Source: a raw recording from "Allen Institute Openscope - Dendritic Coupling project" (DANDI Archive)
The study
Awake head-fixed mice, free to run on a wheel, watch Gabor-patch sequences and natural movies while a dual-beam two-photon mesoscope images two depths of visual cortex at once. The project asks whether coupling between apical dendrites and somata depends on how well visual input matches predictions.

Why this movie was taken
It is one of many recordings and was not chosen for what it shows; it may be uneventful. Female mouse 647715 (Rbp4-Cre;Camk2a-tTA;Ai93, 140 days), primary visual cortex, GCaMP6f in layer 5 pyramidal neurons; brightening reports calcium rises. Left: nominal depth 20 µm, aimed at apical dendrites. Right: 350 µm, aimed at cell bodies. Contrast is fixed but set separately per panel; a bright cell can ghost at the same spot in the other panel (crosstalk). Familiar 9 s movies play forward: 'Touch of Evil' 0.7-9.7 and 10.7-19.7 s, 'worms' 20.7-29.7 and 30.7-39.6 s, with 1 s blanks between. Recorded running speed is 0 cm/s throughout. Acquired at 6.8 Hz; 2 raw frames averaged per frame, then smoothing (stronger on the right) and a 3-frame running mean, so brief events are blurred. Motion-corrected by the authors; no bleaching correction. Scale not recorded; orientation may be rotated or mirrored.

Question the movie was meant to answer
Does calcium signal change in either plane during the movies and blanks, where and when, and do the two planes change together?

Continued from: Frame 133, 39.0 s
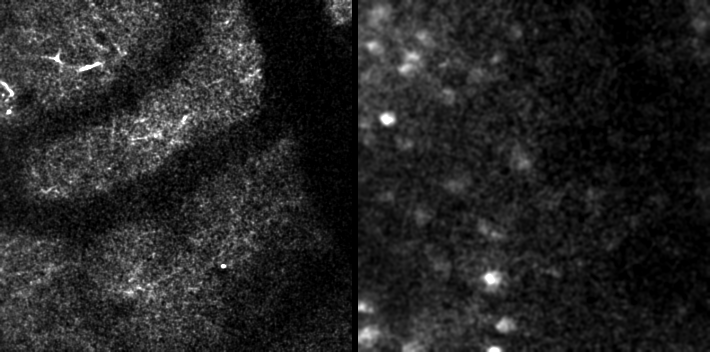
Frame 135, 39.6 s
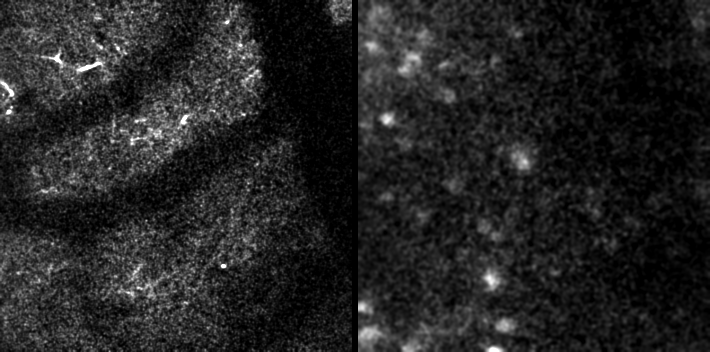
Layer 5 somata and tufts diverge as the 'worms' clip ends: two deep cells clear calcium and a third gains it, while the forked branch stays bright. The soma below the upper cluster dims slightly by 39.3 s and sharply by 39.6 s, and the isolated soma near the lower cluster fades as well, as expected when firing stops or tapers. A broad central soma brightens by 39.3 s and is still rising at the last frame, probably in the middle of a burst. Opposite changes within one plane are hard to blame on depth motion alone.

In the upper tissue, the fork, its neighbouring segment and the curved edge process remain as bright as at 39.0 s, and so do the short branches between the vessels. Averaging probably hides a decline: allowing for it, the branches rise near 39.0 s, peak near 39.3 s and have already fallen to about a third or less by the last moment. That rise, peak and fall fit a brief dendritic or back-propagating spike better than a jump in focus, although the full decay is not recorded. Because separate segments share this time course, they may belong to one tuft or to several driven together; no soma can be assigned to them.

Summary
Layer 5 pyramidal neurons connect deep somata to layer 1 tufts, so either end can raise calcium that GCaMP6f reports. Here discrete activity was sparse: individual somata rose over about a second, stayed up for roughly 1-3 s and faded, probably bursts followed by calcium clearance. Different cells took turns: a corner soma near 3.5 s, central and cluster-edge somata near 6 s, an isolated soma at 11.2 s, several at 15.4-18.0 s, two more at 25.4-26.0 s, and others at 27.5, 29.2, 33.4, 34.8, 35.4 and 39.0 s. The nearest thing to a joint somatic event was about seven cells around 22 s. The whole population never flared together.

Tufts brightened in sets of branches: a fork beyond the lower vessel (3.0 s), an arch with a straight segment (25.7 and 35.1 s), an upper fork with a curved process (27.5 s) and another fork with many segments (39.3 s). Each rose and fell within about a second on a mesh that otherwise changed little, so brief dendritic or back-propagating spikes are likelier than depth shifts, though small motion cannot be excluded.

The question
Largely answered for where and when; not for coupling. Calcium signal changes in both planes, during clips and blanks, but no population response marks every clip onset or end. Several somata did follow the 'worms' clip: seven of 38 sites correlated above 0.6 between its two showings, and agreement across sites was best when the showings were aligned (mean r 0.27, near 0 between different clips). 'Touch of Evil' gave weaker agreement (mean 0.11), with an edge soma repeating well. Discrete events sometimes share a second across planes (3.0, 17.7, 25.4, 34.8 and 39.0 s) and often do not. Diffuse fluorescence rises and falls almost identically in both planes (r = 0.93), probably out-of-focus light, crosstalk or both, so it is not evidence of coupling. Bright branches left no clear imprint below, whereas some bright somata left faint ghosts above, about 10-20% of their own rise. No tuft was traced to its soma, so coupling, and its dependence on prediction, remains unanswered. In other work tuft and somatic events are strongly coupled, while about 40% of somatic events fade before the tuft [PMC6974354].

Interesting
1. One isolated soma flared at the same two moments of both 'worms' showings (about 1.3 and 8.4 s in), and others repeated near 1.8, 4.7 and 5.7 s. They may prefer particular scene content, as in the sparse, timed episodes known from movie responses [PMC8397750]. In a session of the same mouse 11 days later, a soma near the distant cell's expected place again peaked about 4.4 s into the clip, but its identity is unproven and the isolated cell's pattern was not found. Moderate confidence; test with many repeats and shuffled clip order.

2. The arched branch and its straight partner lit 5.0 and 4.4 s into the two 'worms' showings, alongside the repeating distant soma and its neighbour. They could be one neuron's tuft, or tufts sharing its visual drive. Moderate confidence that the branches are active, low that they pair; record a fast z-stack with an activity-independent red label and trace them to their somata.

3. Several somata near the lower field edge stay brighter than the rest in every frame, with only modest events on top. They could fire tonically, buffer calcium differently, or simply express more GCaMP. Confident in the persistence, not its cause; compare with a red expression marker, check for GCaMP-filled nuclei, and make targeted electrical recordings.

